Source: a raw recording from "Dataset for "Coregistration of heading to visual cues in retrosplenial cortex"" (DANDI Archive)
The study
The authors image calcium activity in the posterior dysgranular retrosplenial cortex of awake, head-fixed mice while heading changes relative to a round, air-floated chamber with visual cues on its wall. They ask how this cortex aligns the sense of heading with visual landmarks.

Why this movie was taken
It is one of many recordings in which the chamber, or the mouse, is turned. Here female SKKS112 is turned by its head plate inside a still chamber (first rotation block, lit according to the protocol). Excitatory neurons express GCaMP6s (Slc17a7-Cre transgenic; brighter when calcium rises with firing). One two-photon fluorescence panel; 1.63 µm per pixel, about 780 µm across. The clip runs 0 to 59.6 s, 150 frames 0.4 s apart, each averaging 4 raw frames (timing uses the paper's 10 frames/s; the file states about 20). Heading stays at 0 degrees until about 4.5 s, then increases at roughly 12 degrees/s; a full turn ends at 35.2 s. The picture is digitally turned back and shifted to hold cells in place, so its edges and shading rotate, and focus can vary with angle. It is cropped, lightly smoothed and shown at fixed contrast; bleaching is uncorrected. Cue positions are not recorded.

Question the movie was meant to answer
Does the activity of individual neurons change with the mouse's heading as it is turned, and if so, how?

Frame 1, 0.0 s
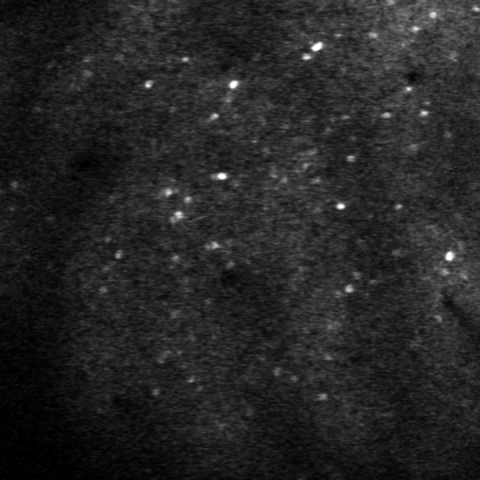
At rest, facing heading 0, this patch of dysgranular retrosplenial cortex holds a sparse set of bright excitatory neurons among many faint ones. A few dozen small somata stand out from dim neuropil, the tangle of axons and dendrites between them. The brightest lie scattered rather than clustered, while the close-up area has only weak cells. Dark gaps, including a streak near one edge, are probably blood vessels, which lack GCaMP6s.

Retrosplenial cortex receives visual input and head-direction signals, the latter largely through the anterior thalamus [PMC10932540]. In other work, some of its neurons fire only around a preferred heading, and landmarks help anchor that preference to the world. Each spike burst lets calcium into the soma, and GCaMP6s brightens over a few hundred milliseconds then fades over a second or more, so the signal trails firing.

Passive turning would engage the vestibular canals and sweep the wall cues across the retina. A heading-tuned neuron should brighten over a limited arc and do so again at the same heading on another turn, although recurrence counts only if the same depth is in focus both times. One frame cannot separate firing from high resting fluorescence, strong expression or better focus, so the cells bright now are not yet evidence of tuning to heading 0.

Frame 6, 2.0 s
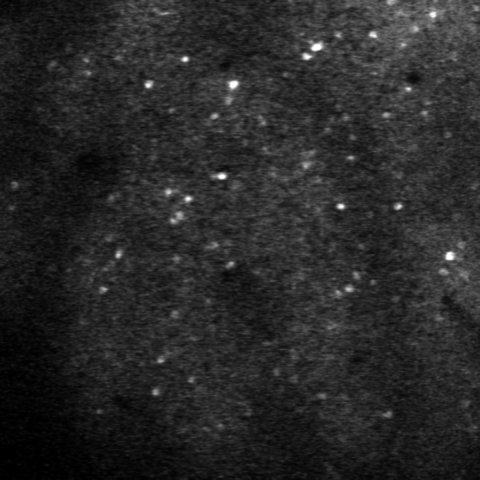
With heading still at 0, the network is not static: a few scattered neurons change brightness in opposite directions while the strongest cells hold steady. In the central cluster, one soma brightens over the first 0.8 s and stays bright, while its neighbour below dims slightly. Several distant cells also brighten, and a few others fade over 1 to 2 s.

Some of this is probably ongoing firing. In other work, retrosplenial neurons fluctuate at rest with arousal, movement and internal input, and the slow fades fit GCaMP6s decay after firing stops. However, the vessel shadows, which carry no indicator, also change outline slightly. A small shift in focal depth could therefore brighten some cells and dim others together, and these frames cannot separate the two.

Either way, turning cannot explain these changes, so they set a baseline of variability that a heading response must exceed. The steadily bright neurons may be persistently active, or simply have high resting fluorescence.

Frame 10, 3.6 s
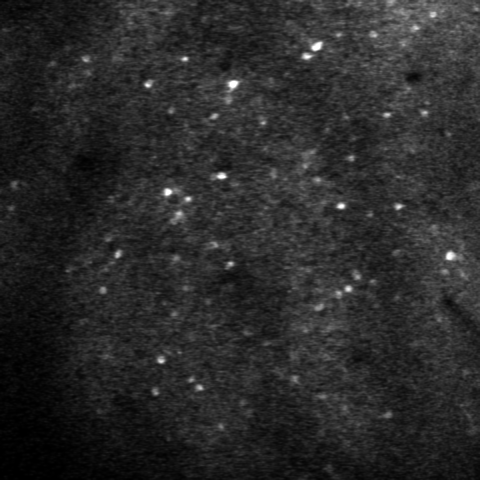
Before any turn begins, individual excitatory neurons probably start firing on their own. In the central cluster, one soma brightens abruptly between 2.8 and 3.2 s and stays bright, while neighbours a few tens of micrometres away hold steady or change little. Farther toward the dim side of the field, another soma emerges from the neuropil at 3.2 s and is clear by 3.6 s beside a nearly unchanged neighbour. A third appears next to the short row of cells only at 3.6 s, so its rise needs confirming.

Such fast, cell-by-cell onsets fit spike-driven calcium entry reported by GCaMP6s better than a shared focus shift, strengthening the case for spontaneous activity. Several cells near the brighter corner dim together, however; with vessel shadows still changing outline, a slight local change in focus could contribute there.

Because heading is still 0, these onsets cannot reflect a change in heading. Internal state, small movements or steady visual input could drive them, but the frames do not say which.

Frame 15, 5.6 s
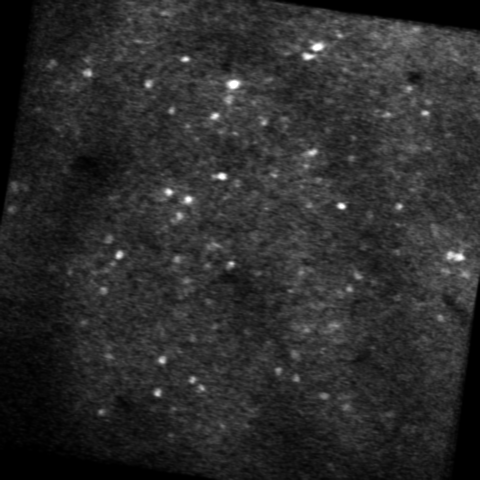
The mouse has only just begun to turn, about 8 degrees by 5.6 s judging from the tilted field edges, and the set of active excitatory neurons is changing, but part of that change started first. A neuron touching the bright cell near the vessel streak brightens at 4.0 s, before the turn, and stays bright. The short row of cells is already fading by then, as expected when GCaMP6s decays after firing ends.

Other onsets coincide with the turn. On the dimmer side of the field, one small soma becomes clear at 4.8 s and persists, and another emerges at 5.2 s and is bright by 5.6 s. One cell of the central cluster also brightens by 5.6 s while its brighter neighbour weakens. These opposite changes argue against a uniform focus shift, although rotation can change focus locally.

Vestibular input, sweeping cues, arousal or a new heading could each drive the later onsets, as could the spontaneous activity seen earlier. Most of the strongest cells stay bright, so this small arc shows no clear heading tuning.

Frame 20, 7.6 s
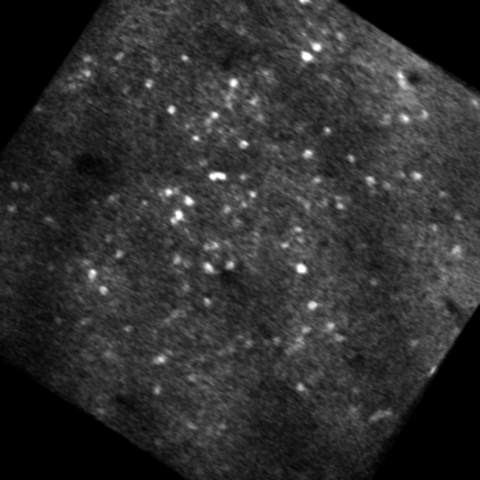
More excitatory neurons come into view as heading reaches about 33 degrees, probably through both changed firing and a shifting focal plane; about three times as many somata brighten as dim. In the central region, a soma beside the dark gap emerges at 6.4 s and is strong by 7.2 s. Another, farther along the same level, follows the same course and is still bright. Such sustained rises could reflect spike-driven calcium entry, while some neighbours nearby change less.

The losses are gradual. In the bright pair near the vessel streak, one soma dims progressively from about 5 s, and its partner loses more than half its signal between 6.4 and 7.2 s. That speed would fit either GCaMP6s decay, with a time constant near 0.7 s in sensory neurons [PMC5898788], or loss of focus. Nearby cells, including the short row, fade over the same period, which favours a local shift in depth. The previously steadiest bright neuron also dims by 7.2 s, and an elongated process, perhaps a dendrite, becomes visible near the opposite edge.

The new onsets could be heading, vestibular or visual responses, or cells brought into focus.

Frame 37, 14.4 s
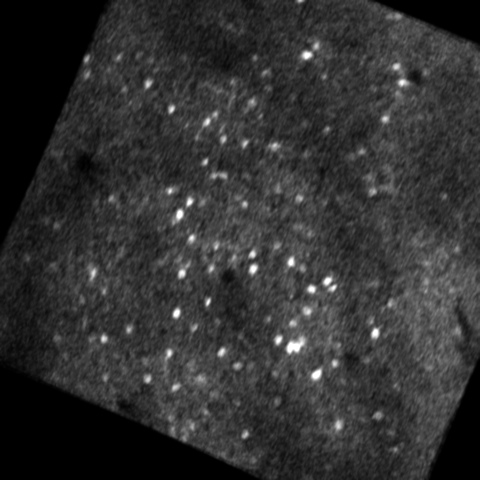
As heading passes from about 35 to roughly 115 degrees, some neighbouring excitatory neurons rise and fall at different times, but many others change together, so altered firing is mixed with a moving focal plane. In the region that changed most, a neuron beside the steadily bright soma emerges by 8.8 s, equals it by 10.0 s and outshines it by 11.2 s, while the original cell dims. A tight cluster nearby brightens between 7.6 and 10.0 s and stays bright. The neuron along the vessel shadow follows a limited arc: it appears at 8.8 s, is strong from 10.0 s, and is still bright at 14.0 s before losing about two thirds of its signal within 0.4 s.

A limited arc resembles heading tuning, and rises over 1 to 2 s fit calcium building up during repeated firing. However, that loss is faster than GCaMP6s usually fades, and it falls in a joint step between 14.0 and 14.4 s, when about twenty somata brighten and a dozen dim across the field. A smaller joint exchange occurs between 9.6 and 10.0 s, when the cluster and the vessel-side neuron strengthen too. The vessel shadow also changes outline, so a focal shift probably explains much of this. A few somata stay bright throughout, either persistently active or bright at rest.

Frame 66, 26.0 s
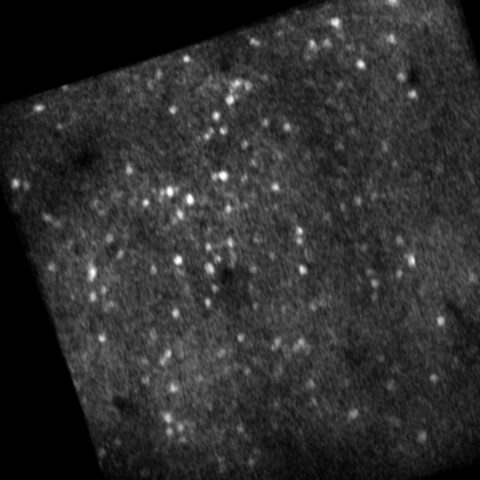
Between headings of roughly 115 and 250 degrees, the visible population of excitatory neurons is replaced and then partly restored, mainly because the focal plane moves, with firing changes added in single cells. The tight cluster strong at 14.4 s falls to about a third by 18.4 s, while another group beside the lower vessel shadow becomes bright. The cluster recovers from 21.2 s and is strong again by 23.6 s. A neuron about 200 µm away dims and recovers in step with it, which a shared change of depth explains more simply than matched firing.

Between 24.4 and 24.8 s many somata appear and others vanish within 0.4 s, including the distant bright pair and much of the lower group, and more fade by 26.0 s. The somata visible at 25 to 26 s include many last seen near 8 to 10 s, at a heading about 200 degrees away, so the plane has probably moved back to that depth.

One neuron behaves individually. Just below the close pair, it emerges from nothing between 20.0 and 22.4 s while the pair stays bright, and it is still visible at 25.6 s. That gradual rise fits calcium building up, making it a candidate response, which heading, vision or arousal could drive.

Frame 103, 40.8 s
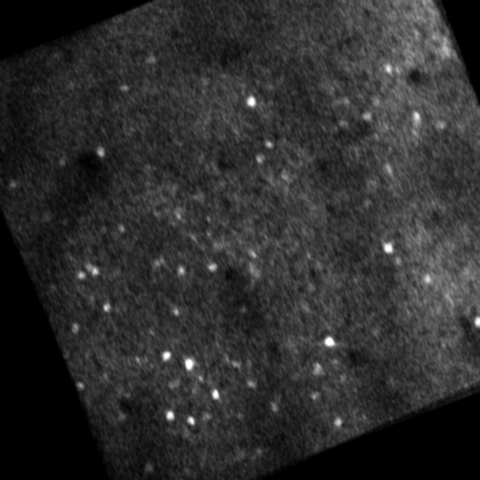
As the mouse completes its first turn at 35.2 s and reaches about 62 degrees on the second, the sampled population of excitatory neurons fades, returns and is then lastingly replaced, mostly through changes in focal depth. Visible somata dim together to a low point at 26.8 s. They return between 27.2 and 28.4 s, and by 28.8 s the tight cluster site and the dense lower group are bright again. Loss and recovery across the field within about 2 s is too coordinated for independent firing. After about 31 s most of these cells fade, leaving a sparse set by 33.6 s.

The later changes are more selective. Beyond the central vessel gap, one soma strengthens gradually from 36.0 to 40.8 s, while an upper neuron fades after 35.2 s and its bright neighbour persists. Near the outer vessel gap, another soma peaks around 36.8 to 38.0 s, then weakens. Such gradual, opposite changes fit calcium accumulating and clearing after altered firing, possibly driven by heading or visual cues. However, that last soma elongates as it fades, suggesting a changing optical section, and the neuron beside a dark streak dims sharply between 40.0 and 40.8 s.

The second turn now allows heading-matched comparison, but these frames alone do not establish recurrence.

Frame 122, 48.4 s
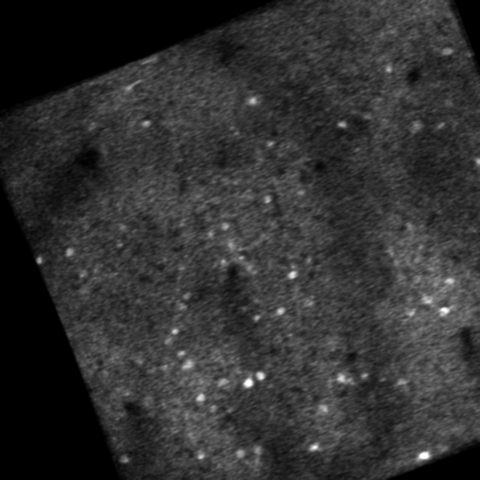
Between headings of about 62 and 155 degrees on the second turn, the set of visible excitatory neurons changes largely in joint steps, so a moving focal plane probably accounts for more of the exchange than heading tuning. Between 44.0 and 44.8 s several somata fade while others emerge across the field; near the outer vessel gap a neuron appears with a short process attached, probably a dendrite. Between 46.8 and 47.2 s about a dozen brighten and as many dim, and the vessel gaps change outline. Independent neurons would rarely switch together in both directions, whereas a new optical section would produce exactly this.

Some changes fall between the steps. One lower soma fades gradually from 41 s and is lost by 44.8 s, as expected when calcium clears after firing stops. Another, beside the small round vessel gap, emerges by 42.4 s and is strongest from about 43.2 s. However, that second cell is lost at the 47.2 s step, and the neuron beside the steadily bright lower soma strengthens at the same step. These remain candidate responses at best; recurrence at matched headings is not established.

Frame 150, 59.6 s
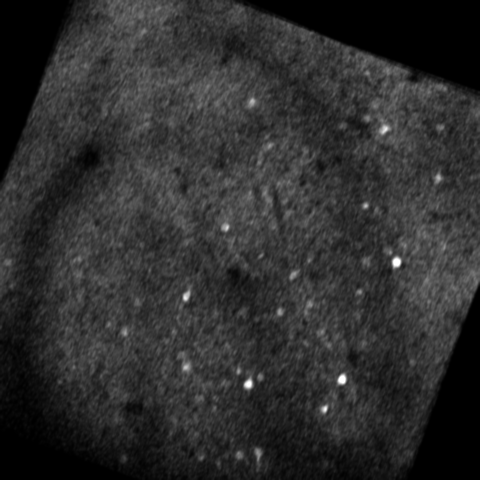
As heading rises from about 155 to 290 degrees, the sampled population of excitatory neurons thins and then partly returns, probably because the focal plane drifts away and partly back. Many somata fade or vanish between 52.8 and 56.8 s, while broad dark bands, probably vessel shadows, become more distinct; several of the lower cells brighten again at 57.6 to 58.8 s. The first turn had a similar joint loss at 26 to 27 s, at roughly the same heading, which supports angle-dependent focus. The cells on show differ between the two, though, so a slower drift in depth is probably superimposed.

Against this, one neuron on the outer side beyond the central vessel gap behaves differently. It is moderately bright from about 49 to 54 s, strengthens from 55.2 s while others fade, and is among the brightest by 58.8 s, consistent with calcium building up during repeated firing. Within the close lower pair, one cell recovers fully while its partner stays dim.

These are the better candidates for heading or visual responses, though even they could reflect depth differences. The clip ends before the second turn is complete, so it shows cell-specific changes during rotation but not proven heading tuning.

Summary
Retrosplenial cortex combines visual and head-direction signals. Each firing bout admits calcium, which GCaMP6s reports with a slow decay. Before the turn, at 2.8–4.0 s, single excitatory neurons probably fired spontaneously while their neighbours changed little.

From about 5 s many more somata came into view, and the population then changed repeatedly, often in joint steps within 0.4 s, as at 14.4, 24.8, 28.4 and 47.2 s. It also retraced its course: somata seen near 8–10 s returned at 25–26 s, and those of 20–24 s returned by 28.8 s. A tight cluster was strong from about 10 to 17 s, weak until 21 s, strong until about 25 s, nearly absent at 26.4–27.6 s, and bright again until about 31 s. A neuron some 200 µm away followed the same course.

The visible population was lastingly replaced by 33–41 s and thinned again at 52.8–56.8 s, with partial recovery. Broad dark bands, probably vessel shadows, became more prominent. Movement of the focal plane therefore probably explains most of the turnover, with real firing changes superimposed.

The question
Only in part. A few neurons change individually: before the turn, just below the close pair at 20.0–22.4 s, and on the outer side after 55 s. The movie does not show that heading sets these changes.

Matched headings about 30.7 s apart test this. The cluster site is bright at 10–17 s (about 65–145 degrees) but shows no comparable signal at 41–48 s. It is bright near 29 s yet dark at 59.6 s, both near 285 degrees. Across the field, almost none of the pattern recurs at the same heading, while similar patterns appear at headings about 200 degrees apart. In a separate recording of the same mouse in which only the chamber turned, the same set of somata stayed recognisable through three turns, so turning the animal itself is the likely source of the shift. A depth change could hide a tuned cell, so tuning is not ruled out. Visual, vestibular and arousal effects also remain unseparated.

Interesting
1. The cluster site had repeated bright episodes on the first turn only. Its neurons might respond to novel motion or arousal and then adapt, but movement in and out of focus is more likely, because a distant neuron rose and fell with it (moderate confidence). Many turns with depth-matched imaging and a calcium-independent red marker would distinguish these.

2. Single neurons switched on at heading 0, before rotation, and stayed bright for seconds. This probably reflects spontaneous or state-driven firing (moderate confidence), and may later add to heading responses. Pupil, face and limb recordings during long stationary periods, in light and darkness, would test it.

3. The broad dark bands, probably vessel shadows, are more prominent by 59.6 s. Vessels could have dilated, or the brain could have shifted relative to the focal plane. I favour the shift, with moderate confidence: in another recording of this mouse being turned, similar bands appeared as somata thinned and faded as they returned. Dye-filled vessels have been used to measure such axial shifts in awake mice [PMC7318612]; a red dextran and a depth stack before and after rotation would separate vessel diameter from displacement.

